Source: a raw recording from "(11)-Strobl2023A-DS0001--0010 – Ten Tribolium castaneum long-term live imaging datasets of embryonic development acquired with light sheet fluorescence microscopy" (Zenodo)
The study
The authors filmed ten untreated transgenic red flour beetle embryos by digitally scanned light sheet microscopy during blastoderm formation. Six carry mRuby2-tagged alpha-tubulin alone; four also carry H2B-mEmerald.

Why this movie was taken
It is one of the single-channel recordings in this collection of long-term live imaging of the tubulin line. One living, dechorionated embryo is shown, with no treatment or stimulus. The line is homozygous ACOS{Ub'ATub-mRuby} #2 (inferred from the paper). Grey is mRuby2-alpha-tubulin under a polyubiquitin promoter, showing microtubules and free tubulin; nuclei have no label of their own. The single panel is a z maximum projection from one direction, so depth is lost and the far side is not shown. There are 41 frames, 6 min apart, from 0 to 240 min, starting about 15-16 h after egg laying (mostly at 20 C). Scale is about 1.29 µm per pixel. The long axis is vertical; anterior and the side facing the camera are unknown. The authors adjusted intensity, possibly per time point, so brightness is not quantitative. The right side is dimmer, probably from one-sided illumination. Very bright stationary surface patches are leftover autofluorescent chorion. Time stamp and scale bar are blacked out.

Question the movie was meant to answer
How do the distribution and organisation of labelled tubulin across the embryo surface change during blastoderm formation, when and where?

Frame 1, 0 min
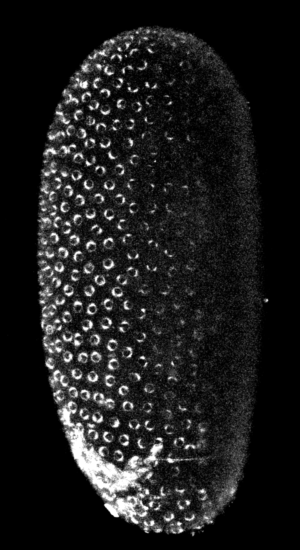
This is a syncytial beetle embryo. Its nuclei share one cytoplasm, and each organises its own island of cytoplasm and microtubules, called an energid. In *Tribolium*, early nuclei divide inside the yolk, move to the surface, and keep dividing there until membranes enclose them as cells. Microtubules grow from centrosomes beside each nucleus, help keep neighbours apart, and at each division are rebuilt into a spindle. The movie follows tubulin through this process, asking where and when its arrays reorganise as the blastoderm forms.

The energids have already reached the surface and are spread as a sparse, fairly even layer, separated by wide stretches of weakly labelled cytoplasm. Each has a bright tubulin rim around a dark centre, which is probably the nucleus: an intact envelope keeps most tubulin out, so the rim would be a perinuclear microtubule basket. Nearly all visible energids therefore look to be in interphase or just entering mitosis, and I see no clear spindles. Many rims are thicker on one side or on two opposite sides, perhaps marking centrosomes, though one-sided illumination could also contribute. No continuous cell-outline network is visible, consistent with a syncytium, although tubulin does not mark membranes. The sparser array on the dim flank cannot be taken as fewer nuclei.

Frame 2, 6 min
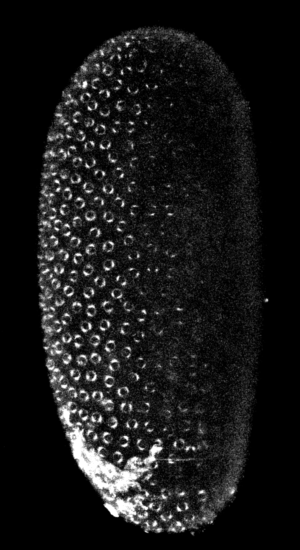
The energids are still between divisions, but their microtubules are probably becoming bipolar as duplicated centrosomes move apart around each nucleus. Several rims that carried one broad tubulin crescent now carry two separate caps, some about a quarter-turn apart and others nearly opposite, joined by a thinner rim. Other energids still have a single crescent, so the change is partial and not perfectly synchronous.

The caps point in different directions in neighbouring energids, so one-sided illumination alone cannot explain them, which strengthens the centrosome reading. In other embryos, motors push and pull centrosomes apart along the nuclear envelope before it opens, which sets the spindle axis; that is probably the process here.

The centres remain dark, so most nuclear envelopes are probably still intact, and I see no spindles. The energids keep their neighbours and spacing, with no sign of added nuclei, which suggests preparation for mitosis rather than division itself.

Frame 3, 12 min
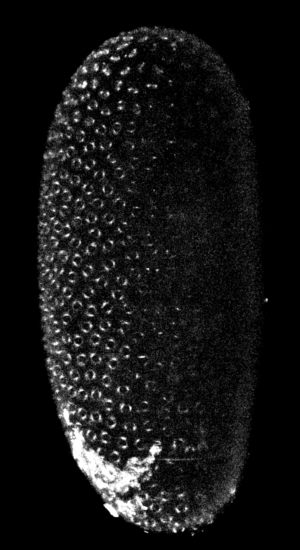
The energids are entering mitosis, and those at the pole opposite the chorion remnant are ahead of the rest. There, dark-centred rims have given way to compact, often elongated tubulin bodies, probably early spindles: once the nuclear envelope opens, microtubules can invade the nuclear space and capture chromosomes. The steep view at the pole could make rings look flattened, but ring shapes were easier to see there at 6 min.

Over most of the flank the nuclei still exclude tubulin, but many now have two caps almost directly opposite each other, with a fainter rim between. This supports centrosome separation and suggests that the perinuclear basket is being replaced by two polar asters. Neighbouring axes still differ.

The stage difference between pole and flank hints at a mitotic wave, as known in other insect syncytia, where cell-cycle signals spread through shared cytoplasm. No separated daughter nuclei are evident yet.

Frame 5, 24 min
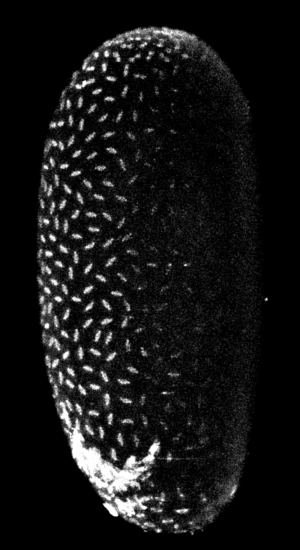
Mitosis has swept across the visible layer, and almost every energid on the flank has turned its perinuclear microtubule basket into a spindle. The dark centres have disappeared and tubulin now fills the former nuclear space, so the envelopes have probably opened enough for microtubules to reach the chromosomes. Spindle assembly passed through bent, two-lobed bodies before reaching the present straight, compact ones, as expected if the two asters joined and the poles then moved fully opposite each other, probably nearing metaphase.

The region by the chorion remnant was last to convert, still showing paired caps and some rings when mid-flank spindles had formed. This strengthens the mitotic wave, which crossed the embryo from the opposite pole in roughly 12 min.

Most spindles lie along the surface, so division should keep both daughters in this layer, though neighbouring axes vary. The flank still has one spindle per former ring. At the leading pole, shorter, closely packed bodies could be later mitotic stages, but the steep view leaves this uncertain.

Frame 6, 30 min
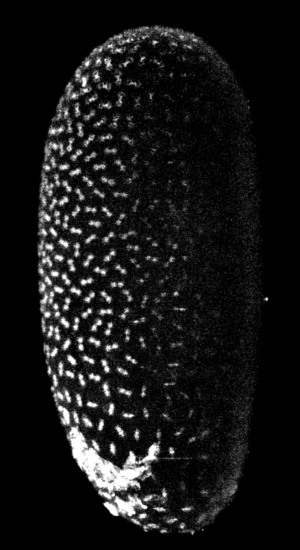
Mitosis has moved from spindle assembly into chromosome separation: the energids on the mid-flank have probably entered anaphase. Their solid, single spindles have become dumbbells, with tubulin concentrated in two lobes and depleted between them. This fits kinetochore fibres shortening toward the poles while sister chromatids, unlabelled here, move apart. Most dumbbells are little longer than the spindles they replaced (about 16 against 15 µm), so the poles have not yet moved far apart and the spindle midzone holds little tubulin.

Exit from mitosis follows the same gradient as entry. Near the chorion remnant many spindles are still solid, probably in metaphase, whereas toward the leading pole the figures have splayed ends and narrow waists, suggesting late anaphase or telophase. This supports the earlier guess that this pole was further along. Anaphase also follows metaphase as a wave in fly syncytia, where both chemical and mechanical signalling between neighbouring nuclei have been modelled (PMC3813724). A travelling change in Cdk1 activity is a reasonable guess here, but tubulin does not report it.

Most dumbbells lie along the surface, so both daughter sets should stay in this layer. Reformed daughter nuclei are not yet clear.

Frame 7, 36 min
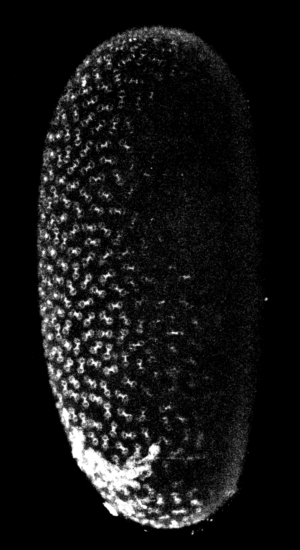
The energids have reached telophase: each former spindle is now probably two daughter nuclei joined by a bundle of microtubules. On the flank, the solid lobes have opened into small tubulin rings with dark centres. Compacted chromatin can exclude tubulin, but reassembling nuclear envelopes are probably also beginning to keep it out.

The midzone, tubulin-poor six minutes ago, is now often the brightest part, a straight bar between the rings. This fits a central spindle, where antiparallel microtubules are bundled and, in other cells, slid apart to separate the daughters. The ring centres lie only about 12 µm apart, slightly farther than the earlier lobes, so modest elongation has accompanied the rebuilding.

Energids near the chorion remnant have also left their solid-spindle stage, while rings farther toward the leading pole are looser and fainter, so the wave persists with a small lag. Most pairs lie along the surface, confirming that both daughters stay in this layer. Nuclear number has nearly doubled there, with no sign of cell boundaries.

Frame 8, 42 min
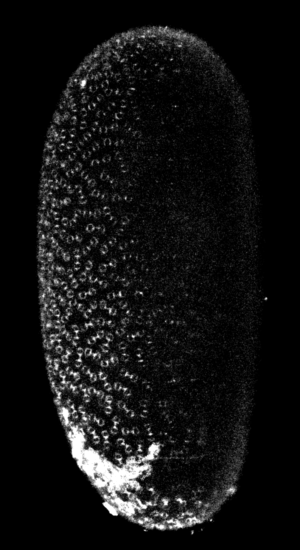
The daughter nuclei are re-entering interphase as their spindle remnants come apart. On the flank, the tubulin rings have widened around larger dark centres. Envelopes have therefore probably closed and resumed nuclear import, swelling the nuclei as chromatin decondenses; this favours true nuclear exclusion over compacted chromatin alone.

The central spindles that bridged sisters have thinned. Many have a tubulin-poor gap between two bright stubs, and other pairs have lost the link altogether, so the midzone bundles are probably disassembling. Sister centres still joined or facing each other now lie roughly 13–16 µm apart, so separation has continued by a few micrometres. Bridge sliding or pushing by the new asters could drive it, and tubulin alone cannot say which.

Bridges persist mostly toward the chorion remnant, while energids nearer the leading pole are largely separate rings, so mitotic exit keeps its gradient. As pairs spread into the former gaps, the layer becomes denser and more even. With no visible cell outlines, this still looks like nuclear division without cytokinesis.

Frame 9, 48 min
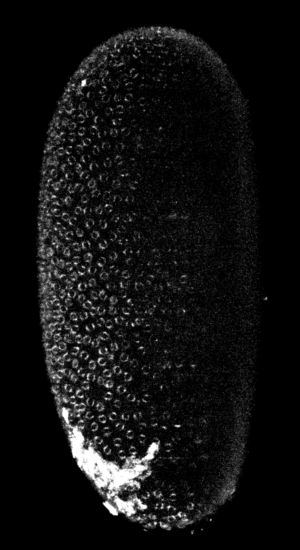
The energids have completed mitotic exit and returned to interphase as independent units, each nucleus within its own perinuclear microtubule basket. The bridges still joining sisters near the chorion remnant six minutes ago are gone, so the central spindles there have come apart and that region has caught up with the leading pole. Tubulin rings are now slightly wider around clear dark centres, as expected if daughter nuclei are still importing protein and swelling.

The bright stubs that faced each other between sisters have given way to arcs along the rims, so tubulin is probably being recycled from midzone bundles into the perinuclear array. Sister pairs are now hard to pick out in the more even layer, perhaps because asters push on all neighbours alike. Some rims have two opposite arcs, possibly early centrosome separation, but this is uncertain. A few centres look filled, perhaps by microtubules above or below the nucleus in projection. No cell outlines followed this division, supporting continued syncytial cycling.

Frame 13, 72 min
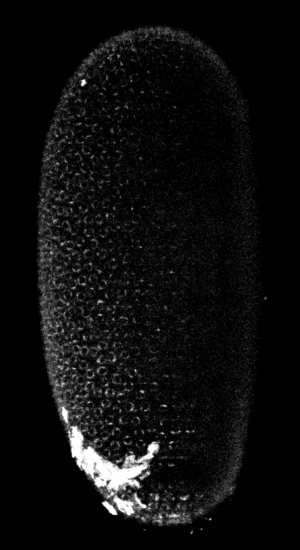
The energids remain in interphase while their perinuclear microtubule baskets loosen. The compact rims present at 48 min were still distinct at 54 min, then became wider, thinner and increasingly broken, until many are now faint loops around dark centres. The nuclei therefore probably still exclude tubulin and may have kept swelling, while the basket is spread over a larger surface or partly dismantled into the cytoplasm. Intensity adjustment could account for some of the fading, but not for the wider rims.

The loosening seems more advanced mid-flank and toward the leading pole, whereas clearer rings persist longer near the chorion remnant. That resembles the earlier mitotic gradient, though focus could contribute.

No new wave of spindles has appeared. The opposite arcs I read at 48 min as possible centrosome separation were therefore more likely leftovers of basket rebuilding, since paired caps led to spindles within about 12–18 min last time. Neighbouring baskets now nearly touch in places, but this is not yet evidence of cell boundaries.

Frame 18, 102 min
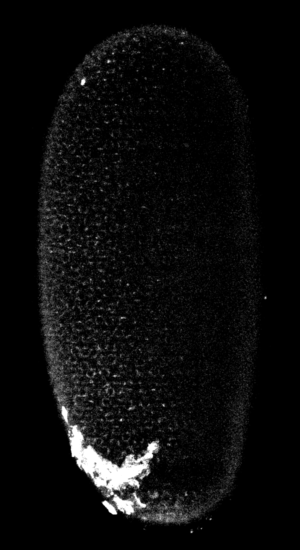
The energids are in a prolonged interphase, and their perinuclear microtubule baskets keep thinning without being replaced by spindles. The wide, broken loops of 72 min changed little until about 84 min, then gradually became fainter. By 102 min, mid-flank and near the leading pole, many are reduced to short arcs and small tubulin spots, while fuller rings around dark centres survive nearer the chorion remnant. Those nuclei probably still exclude tubulin.

The same end-to-end gradient seen in mitosis therefore persists, which strengthens the idea that basket loosening follows the cell cycle, though focus and display scaling could exaggerate it. The spots may be centrosomal foci becoming visible as the basket thins, perhaps before the next mitosis, or simply rim fragments; clear opposite caps are not yet widespread.

Almost 80 min have passed since the spindles of 24 min. Late syncytial cycles lengthen in other insects, but this movie has not yet shown a second cycle to compare. I see no convincing cell-outline network.

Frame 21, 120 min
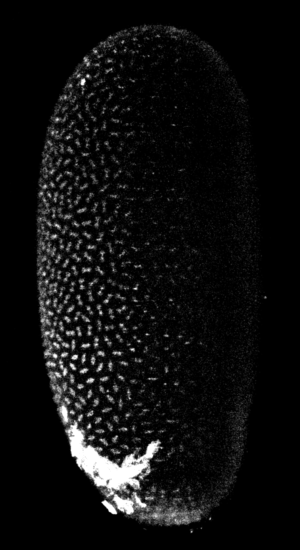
The energids have begun the second mitosis of this movie, and the wave again starts at the pole opposite the chorion remnant. By 108 min spindles had replaced the faint baskets from that pole to beyond mid-flank, while energids nearer the remnant still had paired tubulin spots or broken rings. The spots lay just ahead of the spindles, so many of those at 102 min were probably centrosomes recruiting microtubules. By 114 min spindles had almost reached the remnant.

Mid-flank spindles have now split into dumbbells, probably in anaphase, whereas those near the remnant remain solid, probably near metaphase. Toward the leading pole, smaller, fainter paired bodies suggest later stages. Mitotic entry and exit therefore follow the same path again, which a focus artefact would not produce and which fits a travelling cell-cycle signal, whatever carries it. The spindles are shorter than last time, about 11–12 µm against 15–16 µm, and roughly twice as dense, so each energid has less tubulin and less room.

Mid-flank anaphase recurs about 90 min after the last, so interphase fills most of the cycle. Most spindles lie along the surface, and this wave through neighbouring energids still fits shared cytoplasm.

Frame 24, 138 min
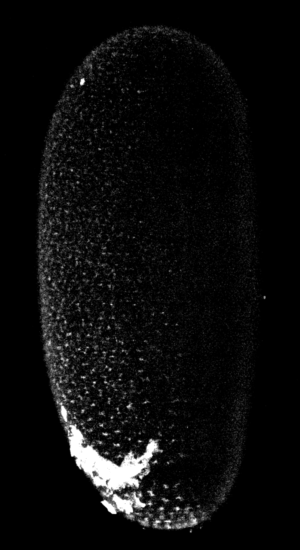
The second mitosis is ending as a wave of spindle disassembly that travels toward the chorion remnant. At 126 min, mid-flank energids already had splayed ends and narrow waists, probably telophase, while spindles by the remnant were still solid. Those split or splayed by 132 min. Now most mid-flank figures have broken down into fine tubulin specks, with short bars remaining mainly near the remnant; these are probably the last central spindles.

Anaphase reached the remnant region some 6–12 min after mid-flank, against no more than 6 min in the first division. The loss of fine tubulin structure shows the same change, with a lag of about 8 min now against about 2 min then. The wave has therefore probably slowed, as fly mitotic wavefronts do from one cycle to the next (PMC3813724), although 6-min sampling makes the figures rough.

Daughters are not rebuilding the bold perinuclear rings seen 18 min after the first anaphase. Smaller nuclei sharing the tubulin among more energids could explain this, as could dispersal into the cytoplasm; limited resolution may add to it. Nuclear number has probably doubled again, but the specks cannot be counted as nuclei, and no cell outlines are evident.

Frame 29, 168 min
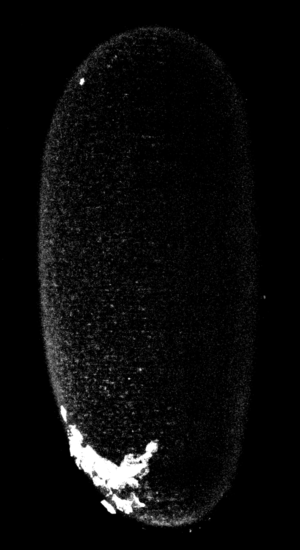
The last energids, those near the chorion remnant, have left mitosis, and the whole visible layer has probably entered interphase. Their short bars broke into spots and small arcs between 144 and 150 min, and by about 156 min this region had only the fine specks already present mid-flank. The central spindles there have therefore probably come apart, completing the disassembly wave.

Since then the specks have faded into an almost even haze, and no new spindles have appeared. Tubulin has probably moved from bundled arrays into finer microtubules and free subunits, although display scaling or focus could contribute to the fading. At the same delay after the first mid-flank anaphase, about 48 min, nuclei still had wide, broken baskets. The weaker arrays now fit smaller energids sharing the tubulin, but also microtubules reorganising deeper around the nuclei, which this projection cannot resolve. I see no cell-outline network, so the haze is not evidence of cellularisation.

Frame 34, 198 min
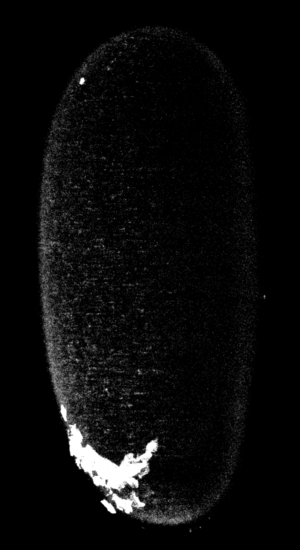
The embryo shows no new mitosis and is probably still in interphase, with its labelled tubulin dispersed. The haze of 168 min persists without resolving into nuclear rings, paired centrosomal spots or spindles. About a third of the brightest mid-flank specks keep their place for 6 min, far more than chance, so some are lasting foci rather than noise; the thin horizontal streaks follow no energid pattern and are probably an imaging effect. The specks could be centrosomal foci or autofluorescent yolk granules.

The timing is informative: 78 min have passed since mid-flank anaphase began, and at that delay in the previous cycle spindles already extended from the leading pole past mid-flank. This interphase therefore appears longer. The tubulin signal is hardly dimmer than it was just before the second wave, when spindles rose clearly out of faint baskets, so a comparable wave should have been visible.

Late syncytial cycles in other insects slow as nuclear density rises: in a cricket, cycle length increases with local density (PMC9259616). In flies, Cdk1 activation is also delayed and zygotic transcription increases; something similar is plausible here.

A longer interphase would also give membranes time to grow between nuclei, but no cell-outline network is visible, so this movie cannot yet say whether cellularisation has started.

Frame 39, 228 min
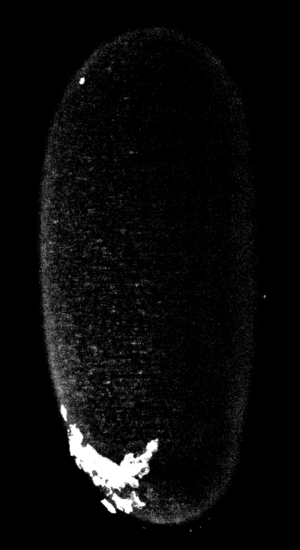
The embryo is still without a visible mitosis, and its energids are probably in a long interphase. It is now 108 min since mid-flank anaphase, whereas the previous cycle ran from anaphase to anaphase in about 90 min. Spindles remained visible somewhere on the embryo for about 30 min in the last wave, so 6-min sampling should not have missed another of similar strength. The faint tubulin texture has also kept much of its arrangement from frame to frame since the last wave ended, whereas both mitoses scrambled it almost completely. A lengthened or halted cycle is therefore better supported than at 198 min.

A few isolated spots on the flank toward the chorion remnant recur in nearly the same places. They could be centrosomal foci or autofluorescent yolk granules, but they neither spread, pair up regularly nor become spindles.

In other insects, such a pause allows membranes to enclose nuclei. Tubulin here forms no cell-outline network, so cellularisation remains unproven.

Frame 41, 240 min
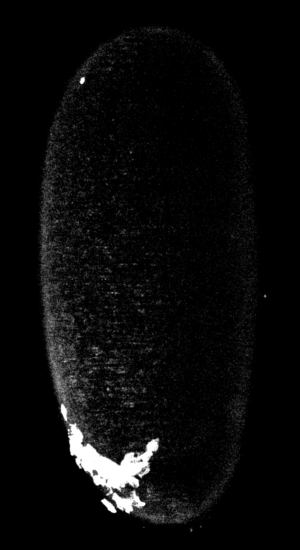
The embryo shows no new mitosis, and its energids are probably still in the long interphase that followed the second wave. No spindles, paired caps or perinuclear rings emerge from the tubulin haze. A few faint spots near the chorion remnant recur, and the rest of the texture changes only slowly, without any travelling order.

Mid-flank anaphase is now 120 min past, about 30 min beyond the previous anaphase-to-anaphase interval, so a longer or halted cycle gains a little more support. The tubulin signal is only slightly below its level just before the second wave, and it has stayed nearly flat since that wave ended. Low signal, bleaching or display scaling is therefore unlikely to have hidden a whole wave of spindles, though arrays too fine or too deep for this projection could be missed. The interphase is not shown to be an arrest; the recording simply ends before another division.

The movie therefore shows two mitotic waves, both starting opposite the chorion remnant, with tubulin cycling between baskets and spindles, then failing to rebuild bold baskets after the second. It ends without a visible cell-outline network, so whether membranes have begun enclosing the nuclei would need a membrane or nuclear marker.

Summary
In this syncytial beetle embryo, nuclei share cytoplasm, and each organises its own microtubule array. At 0 min the energids form a sparse surface layer, each with a perinuclear tubulin basket. Paired caps, probably separating centrosomes, appear at 6–12 min. Spindles then spread from the pole opposite the chorion remnant and fill the visible flank by 24 min. Mid-flank anaphase at 30 min and central spindles at 36 min lead to about twice as many tubulin rings by 48 min, without visible cell outlines. Sister centres are about 12 µm apart at 36 min and 13–16 µm at 42 min. The baskets widen and break up by 72 min and thin to arcs and spots by 102 min.

A second wave starts at the same pole by 108 min, reaching mid-flank anaphase at 120 min. Its spindles are shorter and about twice as dense as the first. They disassemble toward the remnant by about 156 min. No bold baskets return, and tubulin stays a haze to 240 min with no visible third mitosis. Some travelling cell-cycle signal probably times both waves, but nothing here reports what carries it.

Sibling embryos of the same line show three divisions in the same 240 min. The spindle density of this embryo's two waves (about 21 and 42 per 10,000 µm²) matches the second and third waves of two of them. If the siblings begin at the 10th division, as the recordings are described, this embryo probably shows the 11th and 12th.

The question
The movie answers this partly. Tubulin reorganises with the nuclear cycle, as a wave along the embryo rather than everywhere at once. It moves from perinuclear baskets (0 min) to paired caps (6–12 min), spindles (24 min), anaphase dumbbells (30 min), central spindles (36 min) and baskets again (48 min). These loosen by 72 min, and a second round runs from about 108 to 156 min, with late figures near the remnant at 138 min. This sequence is clear on the well-lit flank.

After 168 min the answer is poorer. The signal stays nearly level and only slightly below that before the second wave, so bleaching or scaling alone does not explain the missing arrays; tubulin is probably dispersed or in arrays too fine to resolve. Cellularisation is not shown, the dim flank and far side are unresolved, and the leading pole cannot be named anterior or posterior.

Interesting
1. Both waves start at the same pole, and the second travels more slowly: anaphase lag from mid-flank to remnant was 6–12 min, against no more than 6. Fly mitotic waves also slow with each cycle, but usually run in from both poles (PMC3813724). One sibling's third wave runs in from both poles and another's divisions are nearly synchronous, so a single leading pole is not a rule of this line. I am confident of the shared origin, and fairly so of the slowing. Imaging a Cdk1 sensor every 30 s, with local cooling of the leading pole, would test for a fixed pacemaker.

2. Neighbouring spindles lie along the surface, yet mid-flank axes share no common direction (24–30 min). Cortical or nuclear-shape cues may keep both daughters at the surface without setting a shared axis. I am fairly sure of the mid-flank pattern; on the curved ends projection distorts the axes. Automated 3D axis measurements, then dynein or actin disruption, would test the mechanism.

3. After the second wave, bold baskets do not return and no mitosis follows within 120 min of mid-flank anaphase, against a 90-min previous cycle. Siblings reach a similar haze after their third wave, so the loss of baskets probably belongs to this developmental stage. This could mark cycle lengthening before cellularisation. I am fairly sure that no third wave occurred on the visible flank, but not of its meaning. Histone and membrane markers at constant display settings, with and without transcription inhibition, would test it.

